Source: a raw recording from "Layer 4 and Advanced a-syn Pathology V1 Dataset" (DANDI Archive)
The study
The authors injected alpha-synuclein preformed fibrils, which seed Lewy-like aggregates, into mouse primary visual cortex (V1) and imaged neuronal calcium in vivo, in layer 4 at 3-6 months after injection and in another mouse line at a later stage.

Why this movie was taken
It is one of many runs collected to follow V1 activity. It is a visual stimulation run (DG, read as drifting gratings) in a live Scnn1a-Cre:GCaMP8s mouse, 3 months after injection; whether it received fibrils or was a control is not stated. GCaMP8s, mainly in layer 4 excitatory neurons, brightens when they fire; it does not label aggregates. Left: two-photon fluorescence, fixed contrast. Right: same field, dF/F above each pixel's 30th percentile in this clip, black 0% to white +71%; drops below baseline are not shown, fine speckle is noise and embossed edges are motion. The clip is 59.6 s, 150 frames 0.4 s apart, each averaging 4 raw frames (10 Hz), from raw frames 94-693 of 1500. Frames were rigidly aligned and smoothed; bleaching was not corrected. Stimulus times, depth and scale are not recorded.

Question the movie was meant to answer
Which cells, if any, change in calcium signal during the run, when, and are the changes shared or independent?

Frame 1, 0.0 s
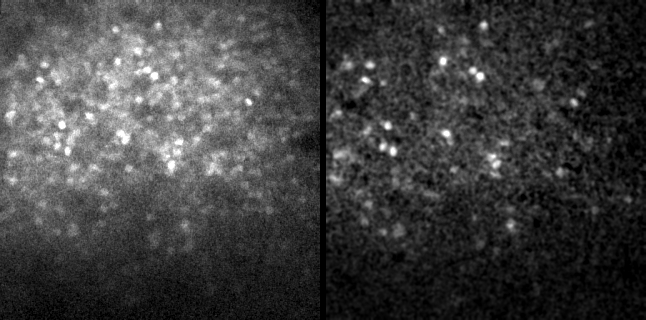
These are mostly layer 4 excitatory neurons of primary visual cortex, the main recipients of visual input relayed from the retina through the thalamus. In other work, a drifting grating moves light and dark bars through each cell's receptive field; thalamic and recurrent excitation, shaped by local inhibition, drives spikes in cells suited to that orientation, direction and spatial frequency. Spikes open voltage-gated calcium channels, and GCaMP8s brightens as it binds the incoming calcium, then fades over hundreds of milliseconds as calcium is cleared. The run asks which neurons respond and whether they do so together; fibril-seeded synuclein could alter this, but this animal's treatment is unknown and aggregates are unlabelled.

At the start, a sparse subset is already active: roughly fifteen to twenty cell bodies stand clearly above their own baselines, some in adjacent pairs or small groups, while most labelled neighbours stay near baseline. These compact, soma-sized rises fit recent firing better than bleaching, which would raise the whole field early on. Shared tuning or common input could explain the coactivity, but without stimulus times, evoked and spontaneous firing cannot be separated. The dim tissue along one side probably has weaker labelling or optical access, so its darkness does not show silence.

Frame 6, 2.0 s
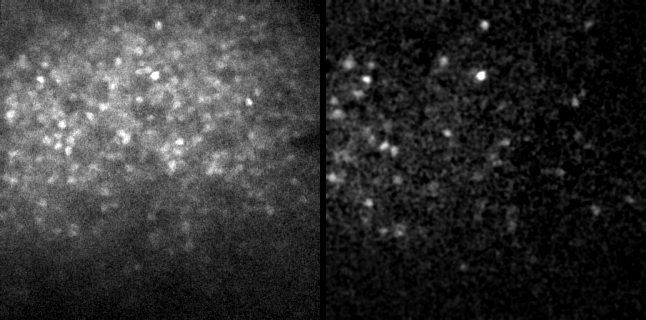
Most of the cells that began active are now firing less, and their calcium is being cleared, but each on its own schedule. The cluster below the field's centre loses about a quarter to a third of its signal within 0.4 s and up to more than half by 1.6 s, which fits the end of a burst followed by GCaMP8s decay. Other somata fade more slowly, so they probably kept firing at a falling rate.

Two touching neurons show the independence best: both start bright, then one loses more than half of its signal by 2.0 s while its partner strengthens, peaking at 1.6-2.0 s. Continued spikes in the partner are the likely cause, since focus drift or bleaching should affect both. A few cells near one edge also hold their signal or rise modestly.

The haze between somata dims as well, so a shared component is falling, perhaps neuropil activity, though early bleaching could contribute. A grating ending or changing direction could produce this mix, but so could spontaneous activity.

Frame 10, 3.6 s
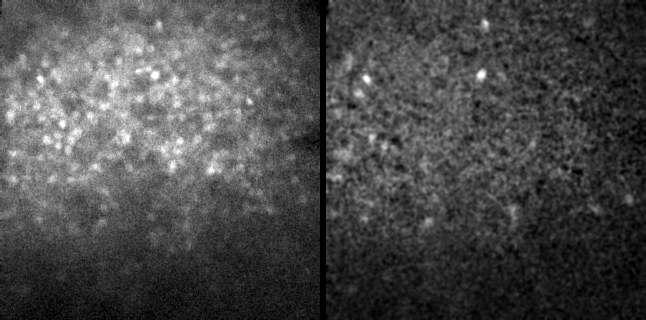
The layer 4 population shifts from separate somatic responses towards a weak, widely shared rise. Until 2.8 s, most active neurons keep their own time courses, and two neighbours near one edge brighten together and hold to 3.2 s, probably from brief common drive. The haze between somata then begins to rise at 3.2 s and climbs sharply across the labelled tissue by 3.6 s. Dendrites and axons taking up calcium during broad synaptic input could cause this, with a grating onset or increased arousal as possible triggers.

Tissue movement is a serious alternative: several cells vanish or leave dark patches at 3.6 s while others sharpen or appear, suggesting a focus change. Sudden soma losses here therefore need not mean that firing stopped. The strong member of the touching pair and another bright neuron still stand out, consistent with continued firing. The rebound argues against bleaching as the main cause of the earlier haze decline.

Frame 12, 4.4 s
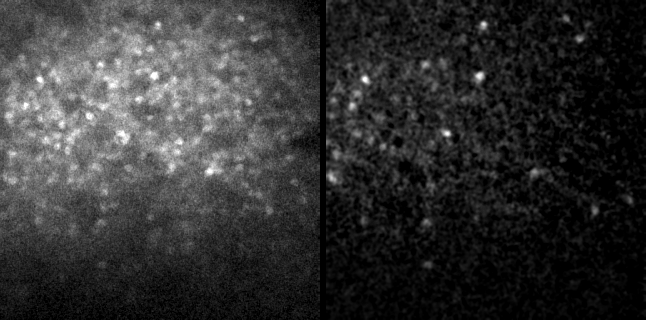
The shared rise collapses while a few layer 4 neurons stay active, separating the widespread component from firing in individual cells. The haze between somata eases at 4.0 s and drops steeply by 4.4 s, yet three strong neurons, present since 3.6 s, keep most of their calcium signal. They are probably still spiking, or emptying a large calcium load slowly. A brief volley of dendritic and axonal input that has ended could explain the haze.

Movement explains part of this, but not all. The tissue slips back into place between 3.6 and 4.0 s, so changes in that step are doubtful. It then stays nearly still sideways while the haze loses another half of its rise. In the same step one neuron near the field's centre doubles its signal, which therefore looks like a firing onset. A small change in focus could still alter the weaker rises elsewhere. The earlier suggestion of broad synaptic input or arousal stays tentative.

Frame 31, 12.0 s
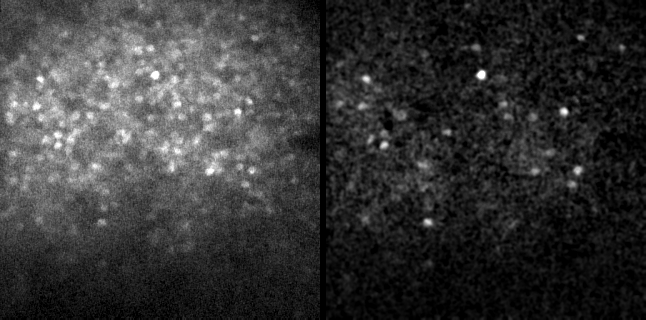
The layer 4 population fades towards near-silence in steps, then becomes active again with a changing mix of neurons. The shared haze dips at 5.6, 6.8 and 8.4 s with rises between them, the clearest at 7.6 s, four seconds after the one at 3.6 s. Its repeated return argues against bleaching.

Two well-separated neurons fire against this decline. Both are bright by 5.2 s, and one reaches its peak at 5.6 s, just as the haze vanishes. They stay raised through 6.8 s, longer than GCaMP8s decay from one brief burst, so they probably keep spiking without strong shared input.

Another neuron climbs from a modest rise at 8.0 s to one of the strongest signals by 10.0 s and stays high at 12.0 s, so it too probably fires repeatedly. The central neuron is strong throughout 8.4-10.8 s and weaker by 12.0 s, whereas two distant neurons are active near 8.0 s and again at 12.0 s. Different tuning could do this if gratings changed. Dark gaps beside some cells show that slight movement also contributes.

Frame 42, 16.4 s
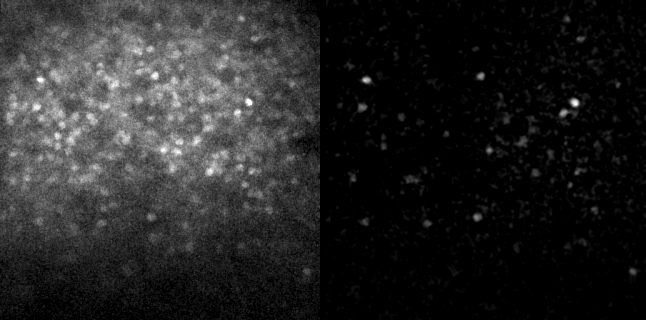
The layer 4 population loses its shared signal again while individual neurons keep separate time courses. The haze between somata dips at 12.4 s, builds gradually to a peak at 15.2 s, then collapses by 16.4 s, probably as dendritic and axonal activity falls, though a focus shift could contribute.

The neuron that was strongest at 12.0 s stays strong to 14.8 s, then weakens over the next 1.6 s. This supports prolonged spiking that now tapers as calcium is cleared. A neuron nearer the centre is active mainly from 12.4 to 14.8 s, whereas another near the opposite edge peaks briefly at 15.6 s.

The clearest new response is in one of two adjacent neurons. It switches on at 14.0 s, sags by 15.6 s, then fires again and overtakes its fading partner from 16.0 s, just as the haze drops. Neither bleaching nor a uniform brightness change explains that, so two bouts of firing are likely. Different tuning or local recurrent input could stagger these responses, but without stimulus times neither can be assigned.

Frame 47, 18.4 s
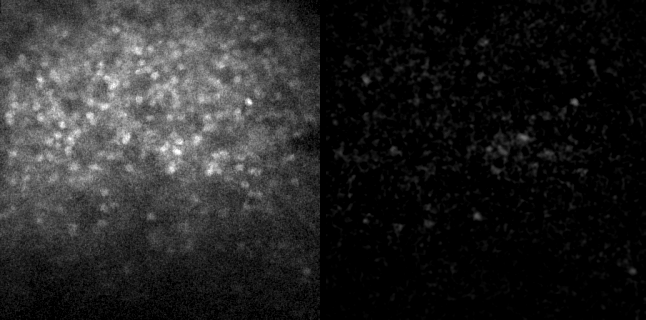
The layer 4 population winds down to one of its quietest states so far, then begins a weak, regional rise. The burst in the stronger of the two adjacent neurons is ending: it stays bright to 17.2 s, drops sharply by 17.6 s and keeps only a faint remnant at 18.4 s, while its partner had mostly faded by 16.8 s. That fits spiking that stopped at different times, followed by calcium clearance. Other active somata also dim together at 17.6 s, so a shared drop in input, or a focus shift, probably adds to each cell's own decay.

The haze is not uniform: it is patchy at 16.8 s, favours one side at 17.2 s, nearly vanishes by 17.6-18.0 s, and returns at 18.4 s, strongest around a cluster just below the field's centre. Local dendritic and axonal activity could produce such patches, but so could slight tissue tilt. With only one frame of return and no strong new soma, a new response is not yet established.

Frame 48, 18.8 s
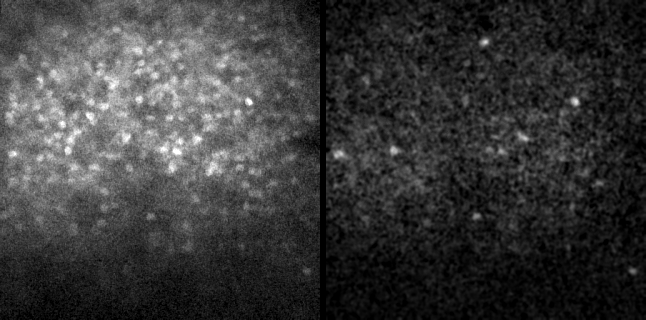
The layer 4 population moves from a weak, regional rise to a broad one, with firing probably increasing in only a few neurons. Within 0.4 s fluorescence climbs about 9-17% across the whole field, proportionally almost as much in the dim tissue, while four widely spaced neurons become compact, strong signals. Spikes in these cells, on top of shared dendritic and axonal activity, would explain both parts. In layer 2/3 of mouse V1, grating-driven neuropil activity is coherent over at least 200 um [PMC5519560]. Because even inactive cells brighten in proportion, a whole-field brightness change remains possible for the haze alone.

The cluster below the field's centre does not lead the bright cells: two or three of its members stay raised, but another fades, as does a distant neuron. Opposite changes in different cells need separate firing, and the tissue stays in place.

This is the fifth shared peak at roughly four-second spacing, after 3.6, 7.6, 11.6 and 15.2 s. Such regularity fits a repeating drive, such as gratings, better than irregular arousal, although neither can be assigned without stimulus times.

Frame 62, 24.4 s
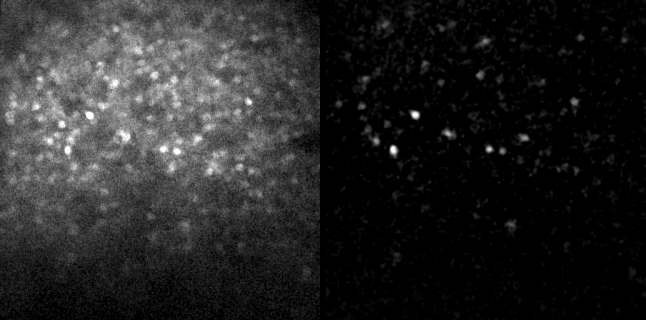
The layer 4 population now produces its clearest shared response so far. By 20.8 s about eight neurons, most of them weak or near baseline at 19.6 s, brighten together; more join by 22.4 s, and most are fading by 23.6 s. Spikes from common thalamic or recurrent input probably drive this, and staying raised for over a second suggests repeated firing. One grating suiting these cells could explain it, but so could spontaneous activity. A focus shift fits poorly, as compact somata brighten in place while many neighbours barely change.

Timing still differs within the group. Of two adjacent neurons below centre, one leads at 20.8 s, they match by 21.6 s, and the other outlasts it at 23.6 s. The haze has collapsed by 24.4 s, while two other neurons stay strong, probably still firing or clearing larger calcium loads.

Of the four neurons highlighted at 18.8 s, only one becomes a strong sustained responder; another fades and returns, so that earlier rise was probably a separate, briefer event.

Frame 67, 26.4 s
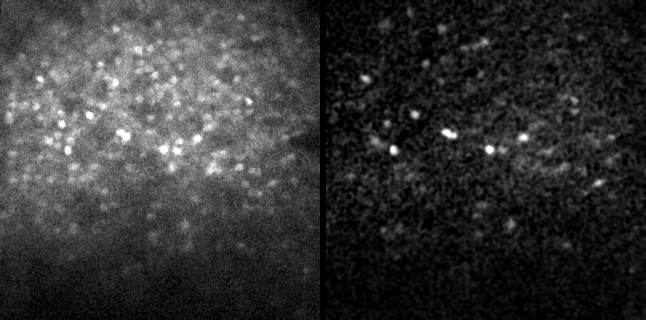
The layer 4 population begins a second, more gradual recruitment before the last response has fully cleared. The two neurons still strong at 24.4 s ease only slowly through 26.4 s, much longer than GCaMP8s would take to decay, so both probably keep firing between the two responses.

A partly overlapping set joins them. A touching pair near the field's centre, active in the previous response and much weaker by 24.8 s, climbs from 25.2 s and is among the strongest signals by 26.0 s. A neuron just below centre is also re-recruited, whereas some of the previous group stay weak. Several separate neurons, including one far out near an edge, rise alongside. GCaMP8s rises much faster than this one-second climb, so spikes are probably accumulating over many tenths of a second.

One neuron stays strong while its close neighbour, equally bright in the last response, stays weak, which a focus shift or uniform brightening cannot easily explain. The haze follows, lifting gradually from 25.6 s, as expected if shared dendritic and axonal activity builds alongside selective firing. A new grating could drive this, as could recurrent spontaneous activity.

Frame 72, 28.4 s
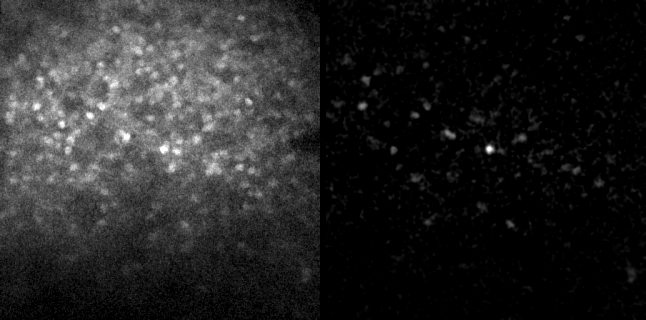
The second recruitment peaks and then unwinds cell by cell, with no common switch-off. The touching pair near the field's centre and another strong neuron hold to 26.8 s, then weaken from 27.2 s. The pair fades over more than a second, so its firing probably tapers, while the other neuron loses most of its signal by 27.6 s, as expected if its spiking ends sooner. One neuron just below centre stays strong to 28.4 s beside a weak neighbour, so it is probably still firing.

A neuron close to one edge, weak at 26.8 s, brightens at 27.2 s and holds to 28.0 s as the others decline. Later firing fits this better than bleaching or a uniform change.

The haze peaks at 26.8 s, eases, then collapses at 28.4 s, probably as dendritic and axonal activity drops. Its last collapse was at 24.4 s, four seconds earlier, which matches the spacing of the shared peaks so far. Somata stay in place through the collapse, so sideways movement is not its cause.

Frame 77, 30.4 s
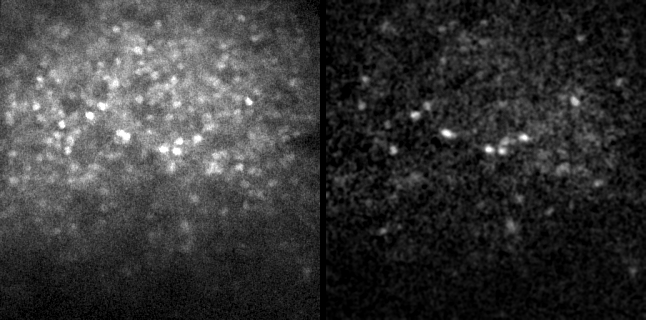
The layer 4 population passes through a near-silent gap, then recruits a small set of neurons together. Until 29.2 s the haze is almost absent and one neuron just below centre carries most of the signal. That outlasts decay from one burst, so it probably keeps firing without strong shared input. A second, more distant neuron flashes on alone at 29.2 s and begins to fade within 0.4 s, as a brief independent burst would.

At 29.6 s the first cell's weak neighbour, the touching pair near the centre and another neuron nearby all brighten within 0.4 s, then strengthen or hold. Spikes from common thalamic or recurrent input would explain this. Within the pair, the members are similar at 28.4 s but one rises further and dominates by 30.4 s, so even touching cells do not respond equally. Another distant neuron joins later, becoming clear at 30.4 s.

The haze returns with them and builds to 30.4 s, about four seconds after its rise at 25.6 s. This favours a repeating drive such as gratings, but spontaneous activity remains possible. Somata brighten in place, so movement is unlikely to explain the main change.

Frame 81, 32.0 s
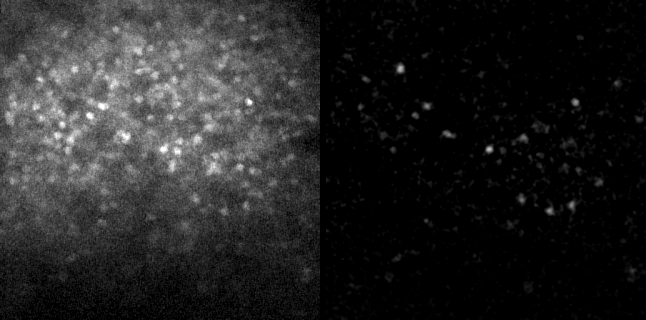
The layer 4 population winds down from its latest recruitment at cell-specific rates while a few other neurons begin to fire. Of the two neighbours just below centre, one loses most of its signal by 30.8 s, so its firing probably stopped early, while the other stays strong to 31.6 s and is still the clearest of the original group at 32.0 s, as expected from continued spiking. The touching pair fades more gradually after 30.8 s. In another adjacent pair, the weaker cell brightens at 30.8 s to match its partner before both decline, so a late burst in that cell is likely.

The haze lasts to 31.6 s, then collapses within 0.4 s across the whole field. Its earlier collapses at 24.4 and 28.4 s make a recurring drive plausible. As it drops, one distant neuron peaks after starting to rise at 31.6 s, and a small group beyond the main active cells becomes distinct. The tissue stays in place through this step, and these cells gain signal while everything around them dims, so new firing is likelier than movement, although a slight focus change cannot be excluded.

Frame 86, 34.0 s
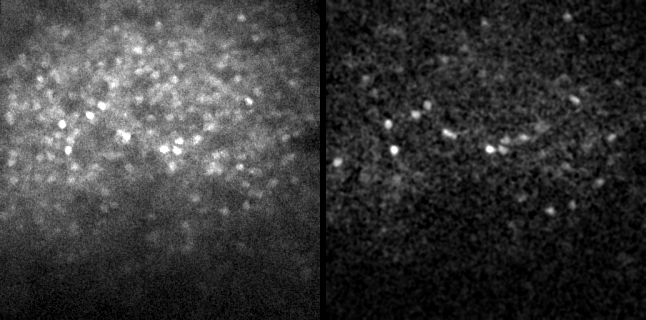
The layer 4 population passes through another near-silent gap, then recruits neurons in a staggered sequence. At 32.4 s the persistent neuron just below centre carries the clearest signal. By 32.8 s its neighbour and the touching pair brighten again, so these cells rejoin much as they did at 29.6 s, probably through shared thalamic or recurrent input.

Other neurons follow their own timing. Two neurons in the small outlying group, already raised at 32.0 s, climb to a peak near 33.2 s, well before the haze does, and then fade. One neuron off to the side climbs from 33.2 s to become one of the strongest by 33.6 s, while a cell close to it stays weak until it jumps at 34.0 s.

The haze builds from 33.2 s, after the first somata. Rises near 25.6, 29.6 and 33.2 s strengthen the case for a repeating drive, such as gratings, without proving it. Slight movement is possible, but it poorly explains these opposite changes.

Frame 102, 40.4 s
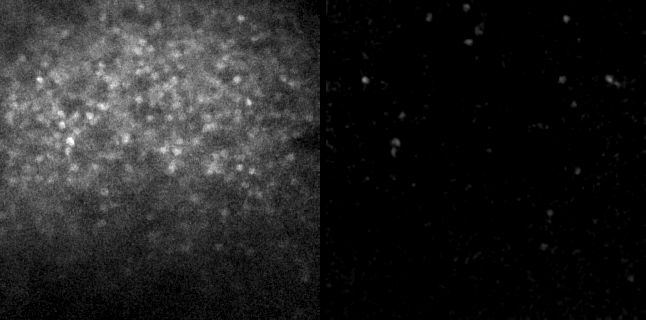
The layer 4 population lets one response fade, recruits a partly different set of neurons, then drops to the quietest state yet seen. Most of the 34.0 s group weakens by 36.0 s. From 36.4 s and clearly by 37.2 s, the persistent neuron just below centre and the strong neuron off to the side brighten again, but only one member of the touching pair does so clearly, so its partner was probably not driven to fire.

By 38.4 s that member fades while other neurons, several farther out, strengthen. One had risen at 35.2 s, weakened, and rose again, which fits repeated firing.

The haze only dips slightly near 36.8 s, peaks at 38.8 s and is gone by 40.4 s. That last step removes 10-14% of the light from every part of the tissue, dim tissue included, with no sideways movement. Reduced dendritic and axonal activity could explain it, but so could a general brightness change, and slow bleaching may add. The strong side neuron's adjacent cell now outshines it; separate firing is likelier than displacement. The missing collapse near 36 s weakens the four-second pattern of collapses, although the peaks at 34.0 and 38.8 s roughly keep it.

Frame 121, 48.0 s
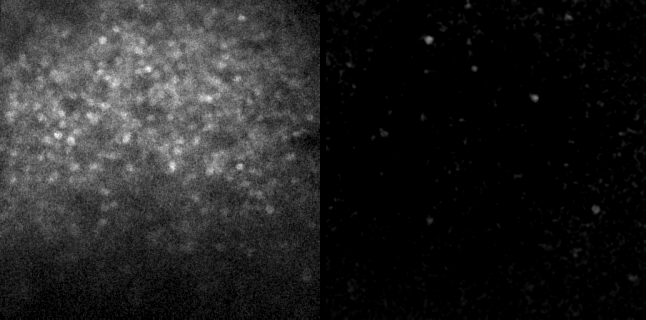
The layer 4 population stays near-silent for several seconds, then recruits a small, mostly new set of neurons. By 41.6 s almost every cell is at or below baseline. One neuron at the far edge follows its own course, clearest at 42.8 s and fading by 44.0 s, so it probably fired without shared drive.

The silence is not flat. Fluorescence across the whole tissue climbs about 10% between 41.6 and 43.2 s, mostly in one step at 42.8 s, although it stays below baseline. That falls about four seconds after the 38.8 s peak, so the shared rhythm may continue with very few cells responding. The tissue also slips sideways in that step, so movement may contribute.

One neuron climbs from 44.0 s, and by 45.6 s it and a second, well-separated cell are strongly active. By 46.4 s a third is bright, and two more distant neurons, one in the dim tissue, reach their peak, so firing is staggered. The second cell weakens first, by 47.2 s, and most of the rest by 48.0 s.

The haze rises with them, even in the dim tissue, then collapses by 48.0 s with the tissue still. Movement near 45.2 s could have added to its rise, but the selective, sequential somatic signals favour firing.

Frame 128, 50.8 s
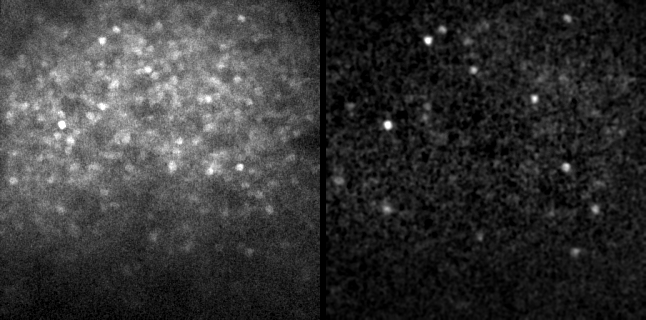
The layer 4 population leaves its quiet state and recruits a widely spaced set of neurons in steps, the clearest shared response since the near-silent stretch. Activity bottoms out at 48.4 s with one neuron still clearly raised. That cell and a few others strengthen at 48.8 s, and by 49.6 s about eight somata are bright together, probably through common thalamic or recurrent input. Several of them were active at 46.4 s, so this is largely the same set driven again.

One neuron follows later: modest at 49.6 s, it becomes the strongest by 50.0 s and holds to 50.8 s, as expected from a burst followed by continued spiking. Others, including a small group near the first cell, are already weakening by then, so their firing probably tapers sooner.

The haze trails the first somata and is broadest at 50.8 s, reaching the dim tissue. Somata also look sharper in the raw fluorescence, so a focus shift may contribute, but it poorly explains the late riser. The shared peaks at 46.4 and 50.8 s again lie about four seconds apart, which supports a repeating drive.

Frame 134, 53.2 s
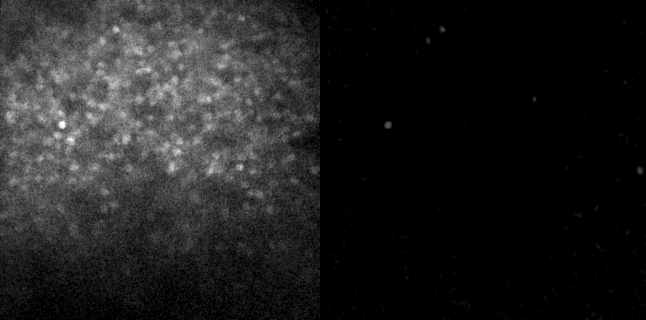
The layer 4 population winds down to another near-silent state, with shared activity ending before the last cells clear their calcium. The haze eases from 51.2 s and is almost gone by 52.0 s, probably as dendritic and axonal activity falls. One neuron loses much of its signal by 51.2 s, so its firing likely stopped first. The strongest stays high to 51.6 s, then fades over about 1.5 s, as expected from tapering spikes or clearance of a large calcium load.

Two close neighbours diverge: the initially stronger cell declines steadily, while its partner almost disappears by 52.0 s, returns weakly from 52.4 s and slightly outlasts it. A small late burst is possible, but so is slight displacement.

By 53.2 s nearly all the tissue lies below baseline, so slow bleaching or defocus may add to the quiet. One cell at the far edge appears only in that frame, too briefly to establish firing. The haze collapse, four seconds after that at 48.0 s, modestly supports a repeating drive.

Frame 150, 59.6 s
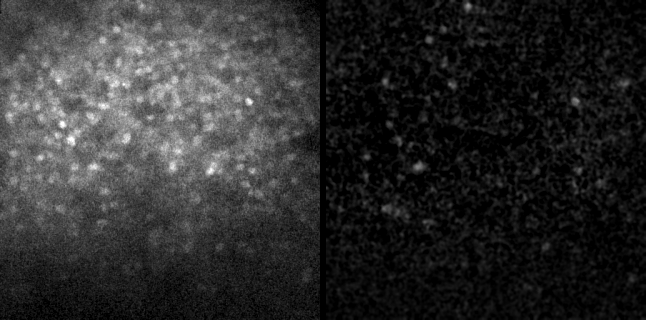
The layer 4 population leaves its quiet state through strong firing in one neuron, then hands activity to a weaker, different set. That neuron, modestly raised at 53.2 s, is by far the strongest signal at 54.4 and 55.2 s, so it probably fires repeatedly. A second, well-separated neuron joins at 54.4 s and strengthens by 55.2 s. Both weaken by 56.4 s, as expected when spiking tapers and calcium is cleared.

The haze starts locally around the second neuron, spreads even into the dim tissue by 55.2 s, peaks at 55.6 s and largely falls by 57.6 s. Its return argues against bleaching as the main cause of the quiet at 53.2 s.

Another neuron, emerging at 57.6 s, is strongest at 58.4 s and fades by 59.6 s, while a cell near it brightens later and partly holds. Staggered firing fits this best, although slight defocus could alter the weaker signals. Haze peaks near 50.8, 55.6 and 58.8 s keep a repeating drive plausible, shared across tissue but expressed by changing cells.

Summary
Layer 4 excitatory neurons in V1 receive thalamic visual input and excite one another; when they spike, calcium enters and GCaMP8s brightens. Here they were active as sparse, changing subsets on top of a weaker shared signal in the haze, probably dendrites and axons. Fifteen to twenty neurons began active at 0.0 s and many faded by 2.0 s, each on its own course. Mixed activity followed, with individual bursts at 5.2-5.6 s and 14.0-17.2 s. The clearest coordinated period ran from about 20.8 to 39 s: one group brightened together at 20.8-22.4 s, and overlapping groups, including the same central neurons, rose again near 26, 30, 33-34 and 37-38 s. Somatic activity was nearly silent at 40.4-44 s, then small, mostly new sets became active near 45.6-46.4, 49.6-50.8, 54.4-55.2 and 58.4 s. Recruitment probably reflects shared input filtered by each cell's tuning and local connections. Slow bleaching or a gradual change of focus may contribute to the later quiet.

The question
The movie answers this partly. Many individual neurons clearly change, and the changes are both shared and independent. Shared recruitment is clearest at 20.8-22.4, 29.6-30.4 and 49.6-50.8 s, when several separated somata brighten together and the haze rises across the tissue. Independence is clearest at 2.0, 5.6, 16.4, 29.2 and 32.0 s, when adjacent cells diverge or single neurons brighten as the field dims. Uniform bleaching cannot explain these opposite changes. The haze is less certain: it rises and falls by similar percentages everywhere, dim tissue included, so a general brightness change could contribute. Sideways movement affects 3.6-4.0, 42.8 and 45.2 s, but not the collapses at 28.4, 32.0, 40.4 and 48.0 s. Without stimulus times, the movie cannot show which responses were evoked by gratings, and nothing here tests an effect of synuclein.

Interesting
Shared peaks recur roughly every four seconds through almost the whole clip: near 3.6, 7.6, 11.6, 15.2, 18.8, 22.0, 26.8, 30.8, 34.0, 38.8, 46.4, 50.8, 55.6 and 58.8 s, with a below-baseline rise near 42.8 s. A grating cycle is the likeliest pacemaker. Two of four other grating runs in this dataset, one from this mouse and one from another, show a similar rhythm, and the one spontaneous run examined, in a different mouse, does not. The rhythm is fairly sure, its cause unproven. Aligning traces to stimulus, running and pupil records would settle it.

The haze follows the first somata at 33.2 and 49.6-50.8 s, but not consistently: over the whole clip neither leads reliably. So the movie does not show that early-firing cells recruit wider activity. Faster imaging with neuropil correction could test the order.

Touching neurons share input unequally: the central pair is about equal at 26.0-26.4 s, one member is stronger at 30.4 s, and only that one responds clearly at 37.2 s. Different tuning within shared input could explain this. Divergence is fairly sure, its cause is not. Repeated gratings at known directions, with volumetric motion control, would test whether it is reproducible.

